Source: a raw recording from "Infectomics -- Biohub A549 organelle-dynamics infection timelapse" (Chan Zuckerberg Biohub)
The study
Live human A549 lung adenocarcinoma cells are filmed on Mantis, a combined label-free and light-sheet fluorescence microscope, under three conditions: uninfected (well B2), dengue virus at MOI 5 (B3) and Zika virus at MOI 5 (B4), 81 fields each. The collection records organelle and cell dynamics during infection.

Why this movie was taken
It is one dengue field from well B3, not chosen for what it shows; it may be uneventful. Left panel: fluorescence, green = CAAX-mScarlet (plasma membrane), magenta = H2B-IFP (nucleus). Right panel: label-free phase of the same field, one plane. There are 11 frames, 120 min apart, from 5 h to 25 h after infection (taking the archive's 'hours post perturbation' as the first frame); 0.260 µm per pixel. Virus was added before filming began. No channel reports which cells are infected. Fluorescence is a projection that may miss part of the cells' depth, reduced in size and shown at gamma 0.7 with fixed contrast; the brightest parts can saturate. Bleaching, drift and focus are uncorrected. Fields of one well can overlap, so they are not independent replicates.

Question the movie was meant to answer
What, if anything, changes in the shape, membrane, nuclei, number and behaviour of cells in a dengue-exposed well over this period?

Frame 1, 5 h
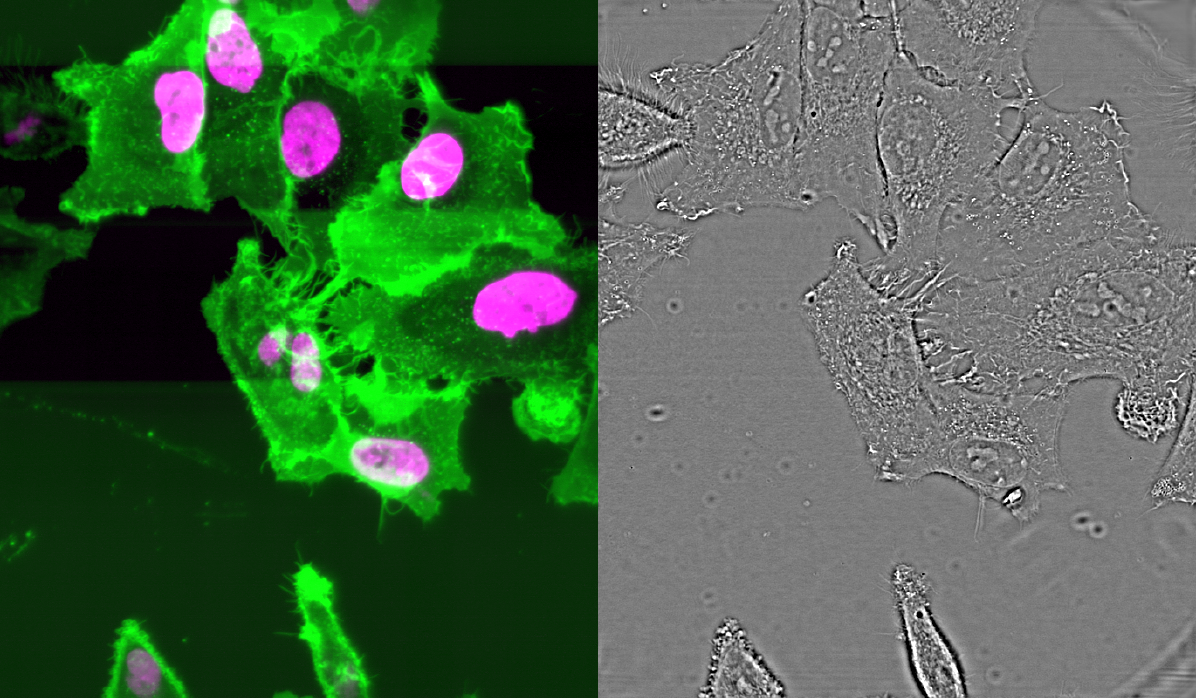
These A549 cells are lung epithelial adenocarcinoma cells that adhere, spread, migrate and divide as loosely joined islands. CAAX-mScarlet is lipid-anchored to the inner face of the plasma membrane, so it shows cell edges, protrusions and some internal vesicles; H2B-IFP marks chromatin. In other work, dengue virus enters by endocytosis, fuses from acidified endosomes and replicates on remodelled ER, with progeny usually appearing from about 12 h or later. The experiment asks whether that cytoplasmic programme alters shape, adhesion, division or survival, although nothing here identifies infected cells.

At 5 h the island looks largely healthy. Most cells are flat and broadly spread, with intact interphase nuclei and distinct nucleoli in phase. Neighbours are joined by overlapping margins and dense filopodia or retraction fibres, suggesting active edges, while open substrate leaves room to migrate. CAAX puncta are probably endosomes and small surface protrusions. One cell at the island's free edge carries chromatin in several separate lobes, probably from an earlier faulty division, common in cancer lines, rather than an early viral effect. A rough, rounded, CAAX-rich knob touches the island's margin but carries no H2B, so it is probably the heavily ruffled tip of a spread cell rather than a dying one. Background bands make membrane brightness hard to compare between regions.

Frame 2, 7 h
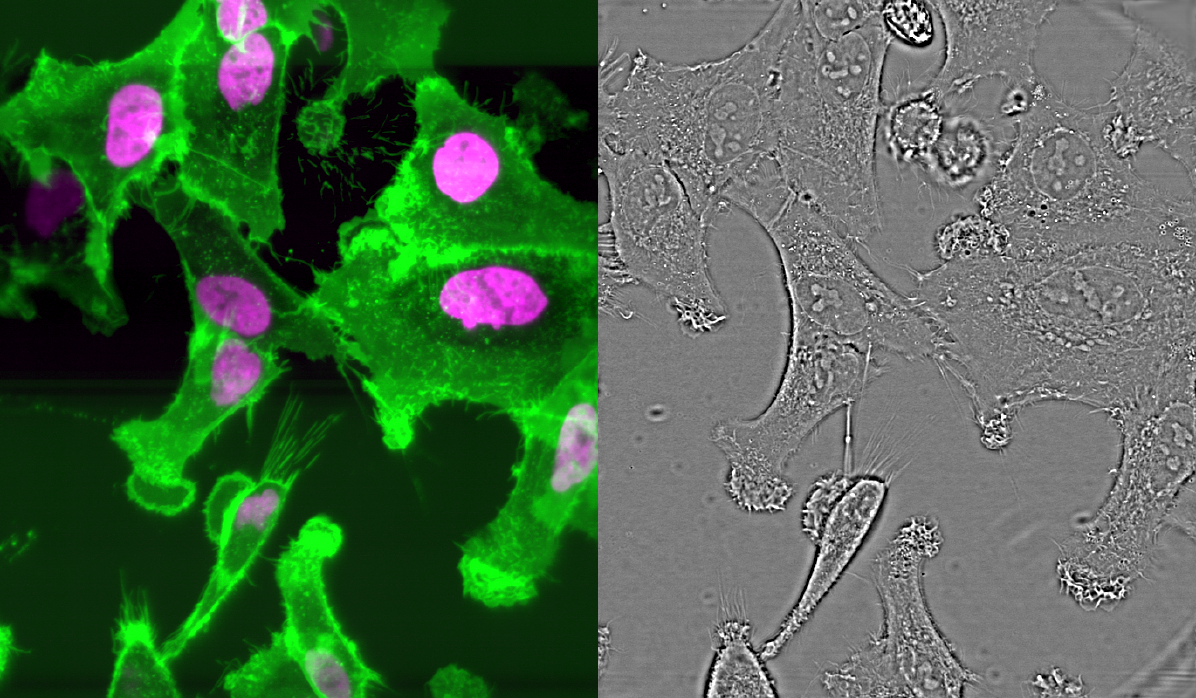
One cell is dividing while the island around it loosens and polarises. The cell that lay between the upper nuclei at 5 h has let go of its neighbours and become two touching, rounded bodies in phase, left standing in a bare footprint crossed by radial retraction fibres. This is probably late cytokinesis: retraction fibres anchor a rounding cell and guide the daughters' respreading. H2B is almost invisible in the pair, probably because rounding lifts the chromatin beyond the fluorescence depth. A separate compact, refractile body with dim H2B at the top edge is probably dead or detached.

Elsewhere several broad cells are replaced by elongated ones ending in thick, folded ruffles, typically built by Rac-driven branched actin. Thin membrane bridges persist across the new gaps. A narrow cell below the island trails a fan of straight retraction fibres from its nucleus-bearing end, evidence that this end recently pulled away.

The cell with several chromatin lobes is no longer recognisable; two cells with single nuclei lie near its former place. The large nucleus retains small buds along one edge. A549 motility and division could explain all this; a dengue effect cannot be inferred.

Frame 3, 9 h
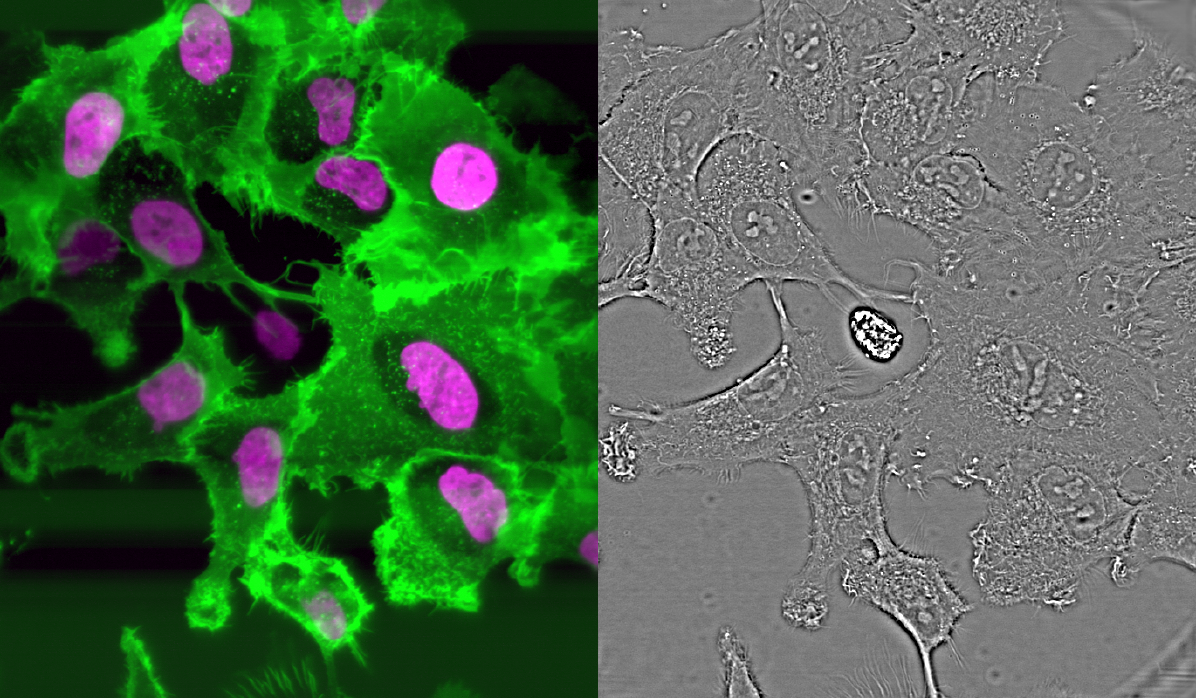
Spreading and renewed contact now outweigh the loosening seen at 7 h, and the division is complete. Where the rounded pair stood, two flat cells now share a border, each with a small nucleus of similar, modest H2B (about 180 and 200 µm², against about 280 µm² for the probable mother at 5 h). They have respread into the mother's footprint and closed most of that gap. Both nuclei are slightly dented, as reforming nuclei often are.

The large cell has flattened further and meets neighbours along fringed margins, while its nucleus has shifted and turned without losing the buds along its edge. A persistent rough nuclear outline across changing cell shape suggests a stable nuclear abnormality rather than early breakdown. The neighbour below has moved in against it and widened its ruffled front. Upper-left cells stay joined to the island by thin, taut membrane bridges, probably stretched contacts left as cell bodies moved apart.

A compact, highly refractile body with dim H2B and almost no CAAX outline sits in a gap, probably a dead cell or remnant. It may be the similar body that lay at the top edge at 7 h, drifted in. Most cells keep interphase nuclei and nucleoli, with no infection-specific change evident.

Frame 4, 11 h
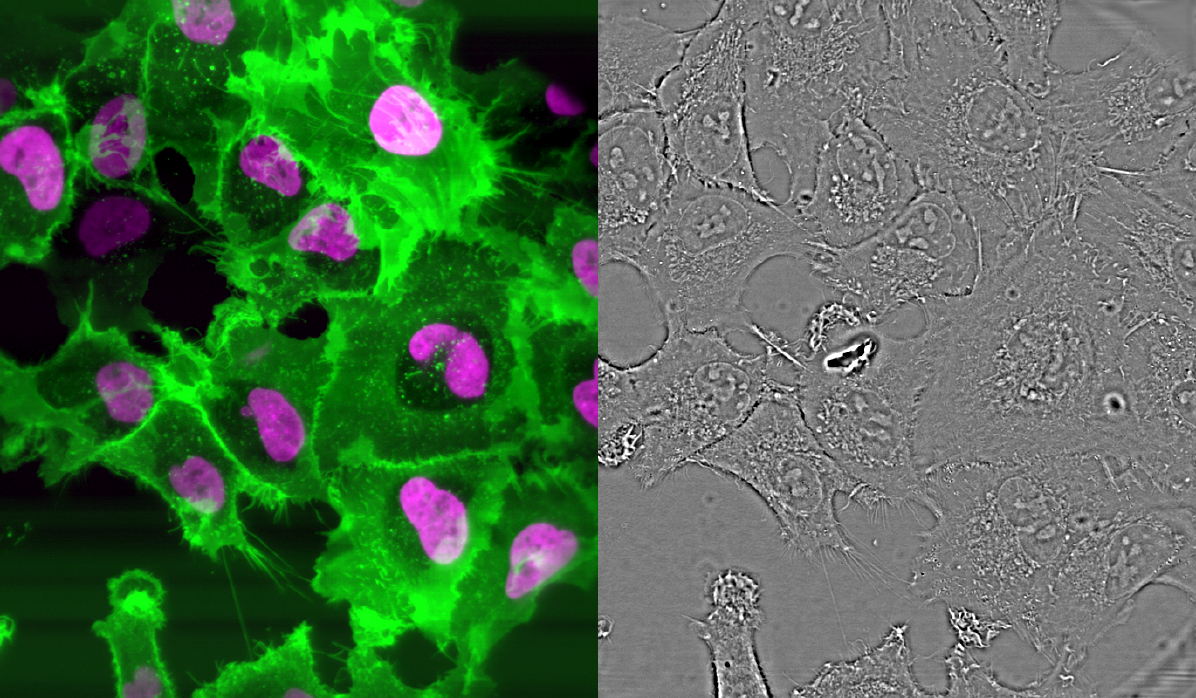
The island is closing its gaps as cells crawl inward and rebuild contacts. The narrow, necked cell, still recognisable by the small bud on its nucleus, has spread into a broad sheet beside the large cell. The compact cell below appears to have followed it upward, leaving retraction fibres pointing back toward its earlier position. The ruffled neighbour has flattened, and its border with the large cell is now a continuous fringed seam.

The large cell's nucleus has bent into a horseshoe around a cluster of CAAX puncta and phase granules. These are probably endosomes or Golgi-derived vesicles near the centrosome, pressing on an already irregular nucleus. In other work, flaviviruses remodel perinuclear ER and cytoskeleton, but one cell without an infection marker cannot support that link here.

The probable dead body now lies against the spread cell beside a curled ruffle, its H2B reduced to a faint streak. Engulfment is possible, but the cell may simply have crawled beneath it.

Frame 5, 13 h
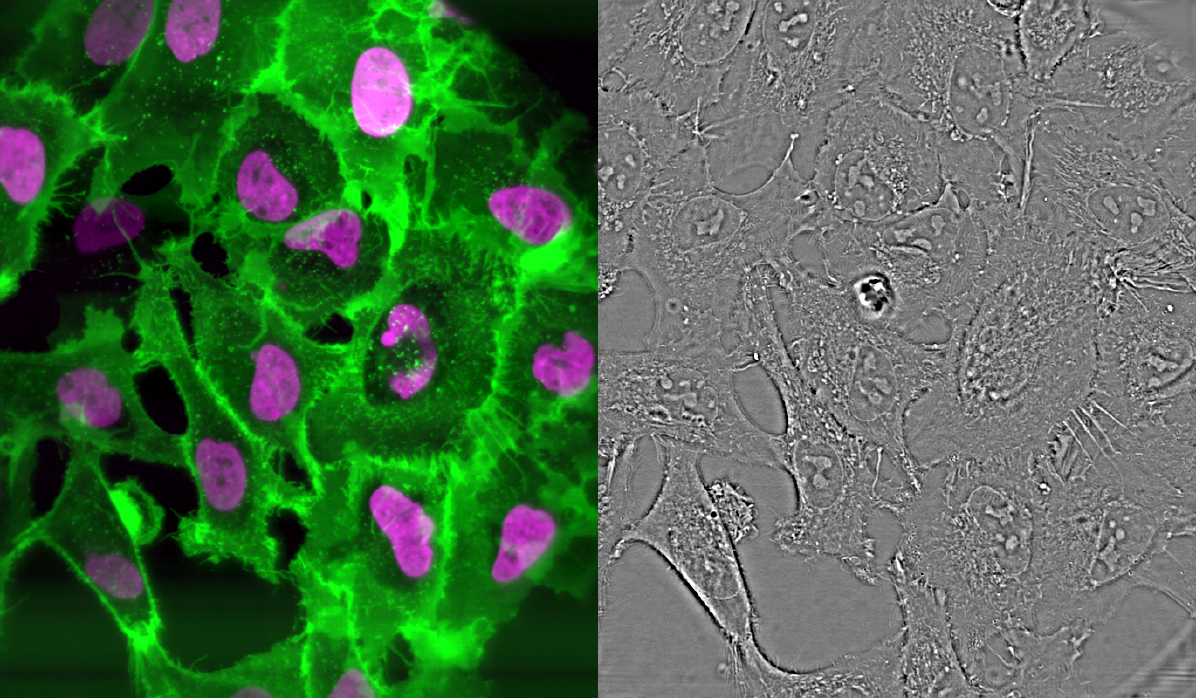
The large cell's nucleus is deforming further. Its horseshoe has thinned into two lobes joined by a dim strip of H2B, with a bright bud at one tip, while CAAX puncta fill the hollow and overlap the chromatin. Probably the crowded centrosomal region, and the forces anchored there, keep indenting a weak nuclear envelope. Chromatin is not condensing throughout, so this does not yet look like apoptosis, and infection remains unproven.

Around it, cells keep filling space. The compact follower has stretched a long arm alongside the spread cell, narrowing the gap there. Below, a taut, elongated cell has reached the island, probably the ruffle-tipped cell that was climbing from the lower edge. The strongly ruffled upper cell has lost most of its folds.

The dead body has rounded up and now lies over the neighbour above, its faint H2B within that cell's outline. This weakens my suggestion that the spread cell engulfed it; uptake by the neighbour remains possible.

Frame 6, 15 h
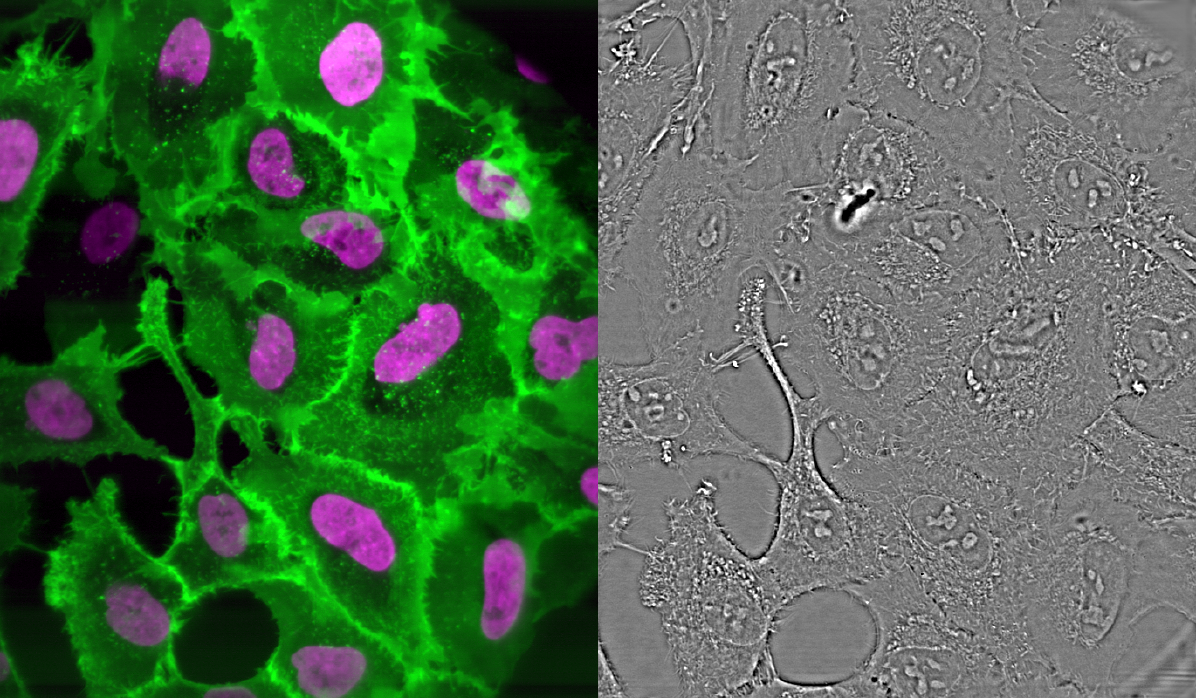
The large cell's nucleus has recovered from its indentation. The horseshoe has filled out into an elongated nucleus with H2B throughout and small buds still along one edge, while the CAAX puncta now sit mostly beside it. Folds remain visible in phase. This reversal argues against my picture of progressive deformation: the chromatin was probably displaced by the crowded organelle region, then sprang back once that pressure shifted. It also argues against early apoptosis.

Below, the follower's long arm has narrowed to a stalk with a knobbed tip, tethered to neighbours by side fibres, probably a retracting process still held by adhesions. The taut lower cell has shortened and spread into a broad, ruffled sheet. Cells now enclose the lower gap as a smooth, rounded hole, suggesting tension along its margins.

The refractile body has shifted again, onto the border of the cell above, so it more likely rides on the surface than inside a cell. I see no mitosis, and nothing specific to infection.

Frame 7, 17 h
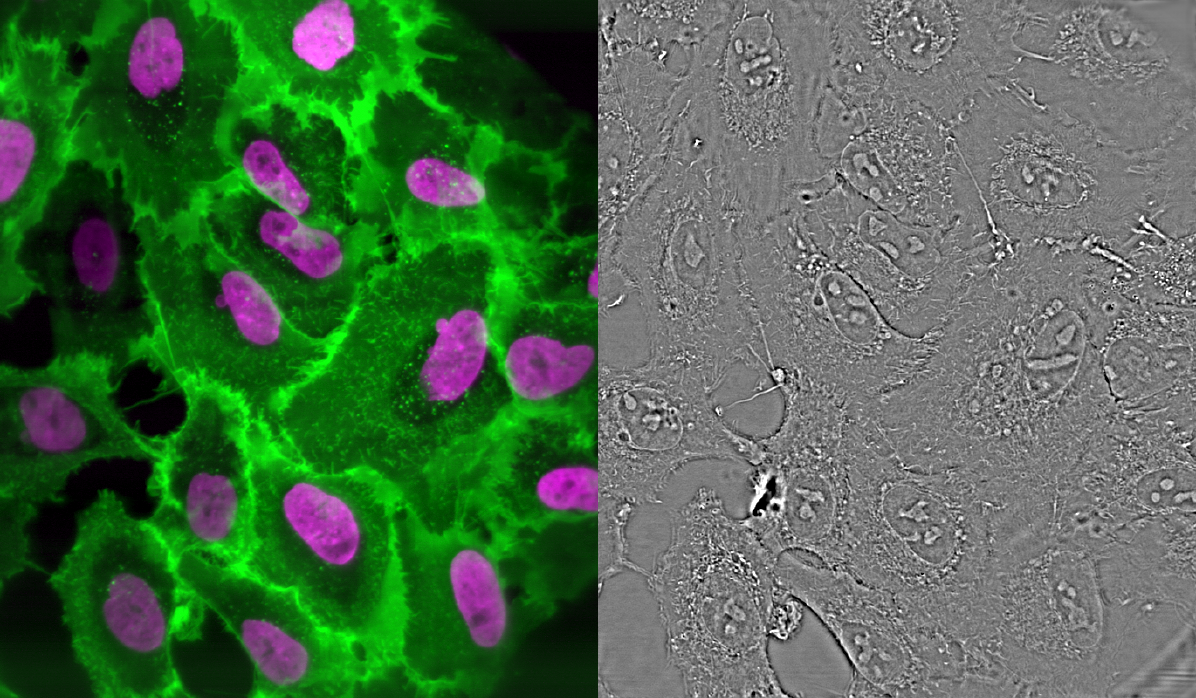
The island is packing more tightly as cells slide over and against one another. Above the large cell, three cells have drawn their nuclei into a stack. The middle cell's lower margin has advanced to curve past the spread cell's nucleus, and its own nucleus is now notched. CAAX membrane with sharp edges crosses these nuclei, probably because thin sheets of neighbouring cells overlap them, so the notch is more likely mechanical than the start of fragmentation.

The follower has pulled in its long arm and spread around its nucleus, leaving thin fibres and a small knob where the tip was held, which supports the retraction proposed at 15 h. Below it, another cell has stretched across the rounded hole and narrowed it.

The large cell's nucleus stays filled out and keeps its bud, so the recovery has held. The refractile body has left its former site; a similar one now lies beside the follower, but I cannot tell whether it is the same. I see no mitosis or clear new death, and nothing specific to dengue.

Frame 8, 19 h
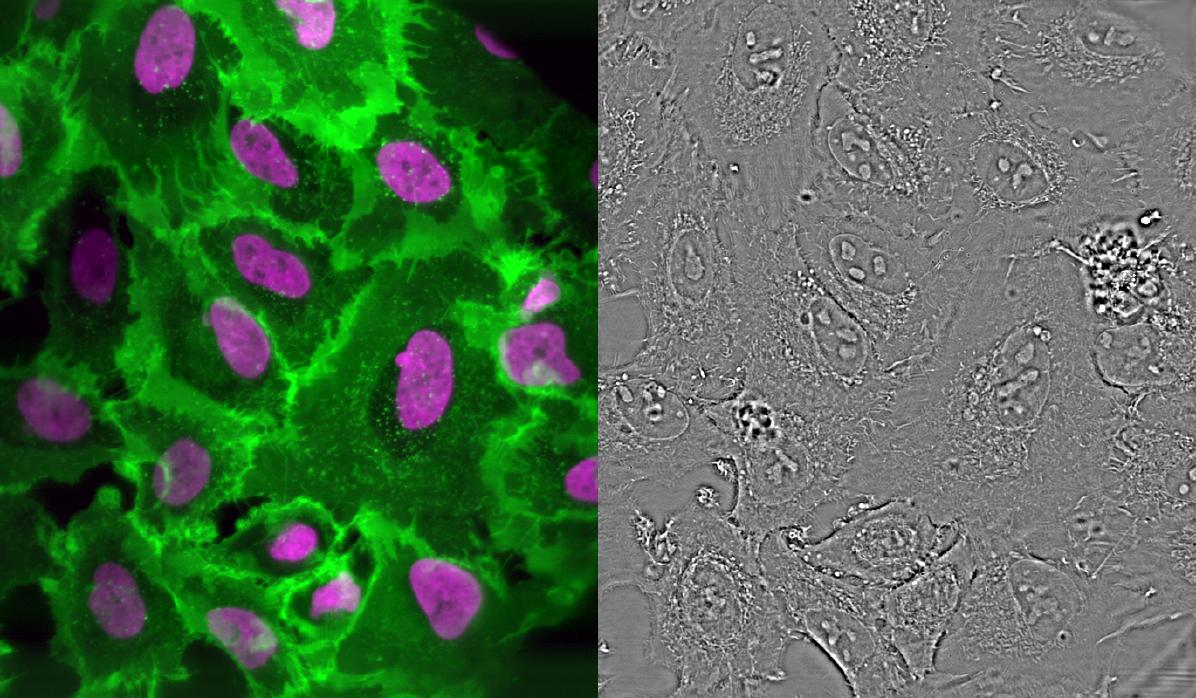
The cell below the large one has probably divided, adding to the division completed by 9 h. Its single broad nucleus of about 320 µm² has been replaced by two small, bright, compact nuclei of about 120 µm² with nearly equal H2B, in neighbouring small cells with thick CAAX borders. Their nucleoli are indistinct in phase, as expected of daughters in early G1 whose chromatin is still decondensing. Mitosis itself fell between frames, which two hours allows. A small gap beside them suggests that the mother rounded and pulled away from its neighbours.

At the opposite side of the large cell, a blebbed, strongly refractile mass now carries a small, bright H2B fragment, probably an apoptotic cell. It may be the cell whose nucleus lay at the field edge at 17 h, though drift-in is possible. It lies against a neighbour whose nucleus was already notched at 13 to 17 h, so that shape cannot be blamed on the dying cell.

The notched nucleus above the large cell is smooth again, supporting mechanical deformation, and the gap above the follower has closed. Division and death occur side by side, but neither can be tied to dengue.

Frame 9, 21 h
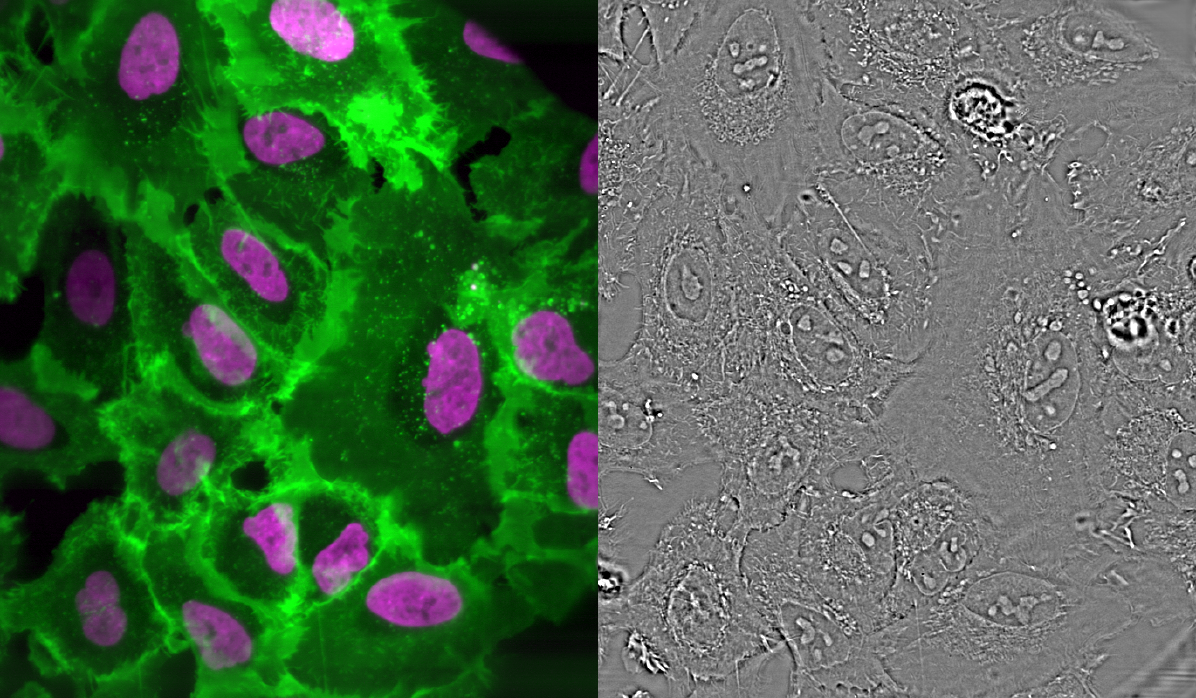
The tissue is losing a cell, clearing a corpse and filling the vacated space. The cell above the large one no longer has its nucleus; a compact, refractile body now sits nearby beside dense CAAX folds, and fresh gaps have opened. It probably rounded up and died or detached, although mitotic rounding beyond the fluorescence depth cannot be excluded, since the pair dividing at 7 h also showed almost no H2B. The large cell's sheet has advanced into that territory, so living neighbours are resealing the layer.

The apoptotic mass from 19 h has shrunk, leaving CAAX vesicles and two tiny H2B specks near the large nucleus. Its remains probably fragmented, and a neighbour may be engulfing them, though they could lie on the surface. The adjacent nucleus keeps the notch it had before the death.

The paired small cells now have larger, irregular nuclei with distinct nucleoli and face each other across a shared border, strengthening the case for division. At the lower left, one nucleus has pinched at its waist. These late losses may be ordinary turnover; dengue remains unproven.

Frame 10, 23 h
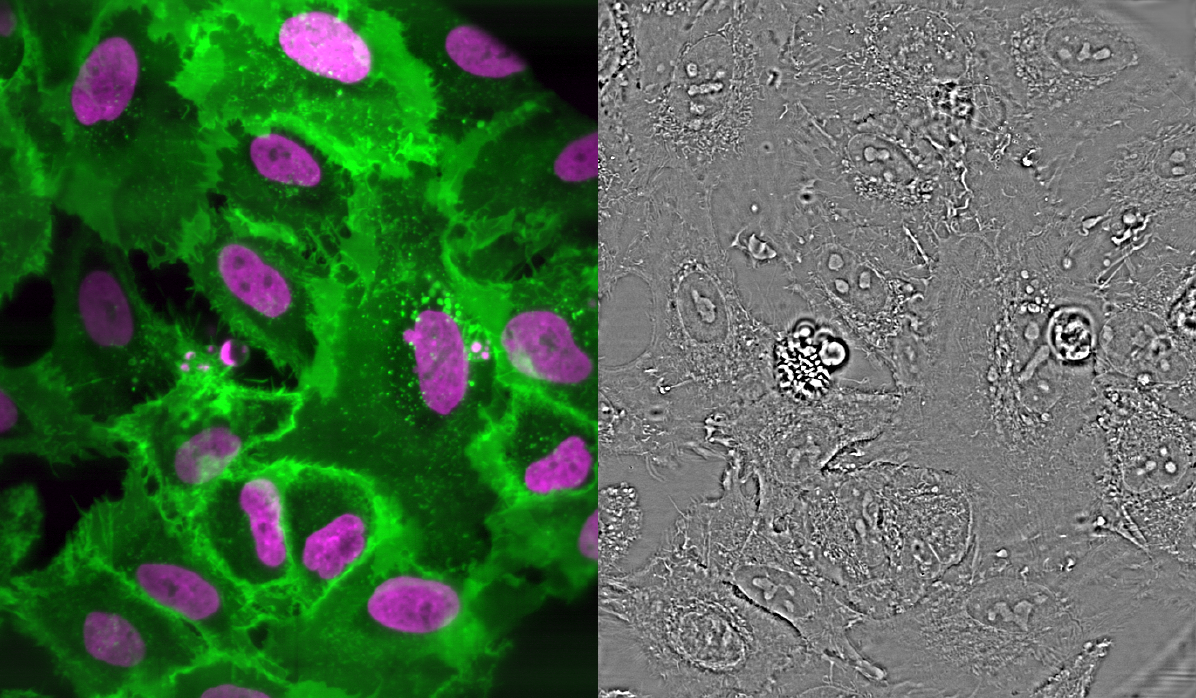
The spread cell beside the large one has died by apoptosis. At 21 h its budded nucleus was intact with nucleoli. Now its place holds a blebbed, refractile mass containing several H2B balls, one with chromatin packed into a crescent, typical of caspase-driven condensation. The collapse took under two hours and left bare substrate crossed by fine membrane fibres. The follower's ruffled margin borders the corpse and may begin clearing it.

Beside the large nucleus, the older corpse's H2B specks now lie next to a round refractile body, and swollen CAAX vesicles crowd the nucleus. This favours uptake and digestion by the large cell, although the remains could still sit on its surface. Above, the gaps from 21 h have largely closed and the dense folds have spread. No daughter pair has appeared where the refractile body sat at 21 h, which favours death over mitosis there.

The lower-left nucleus pinched at 21 h is smooth again, so that shape was transient. Losses are accumulating. Uninfected fields filmed the same way show few blebbed masses at this age, so a dengue contribution is plausible, but no marker shows that these cells were infected and turnover or imaging stress remains possible.

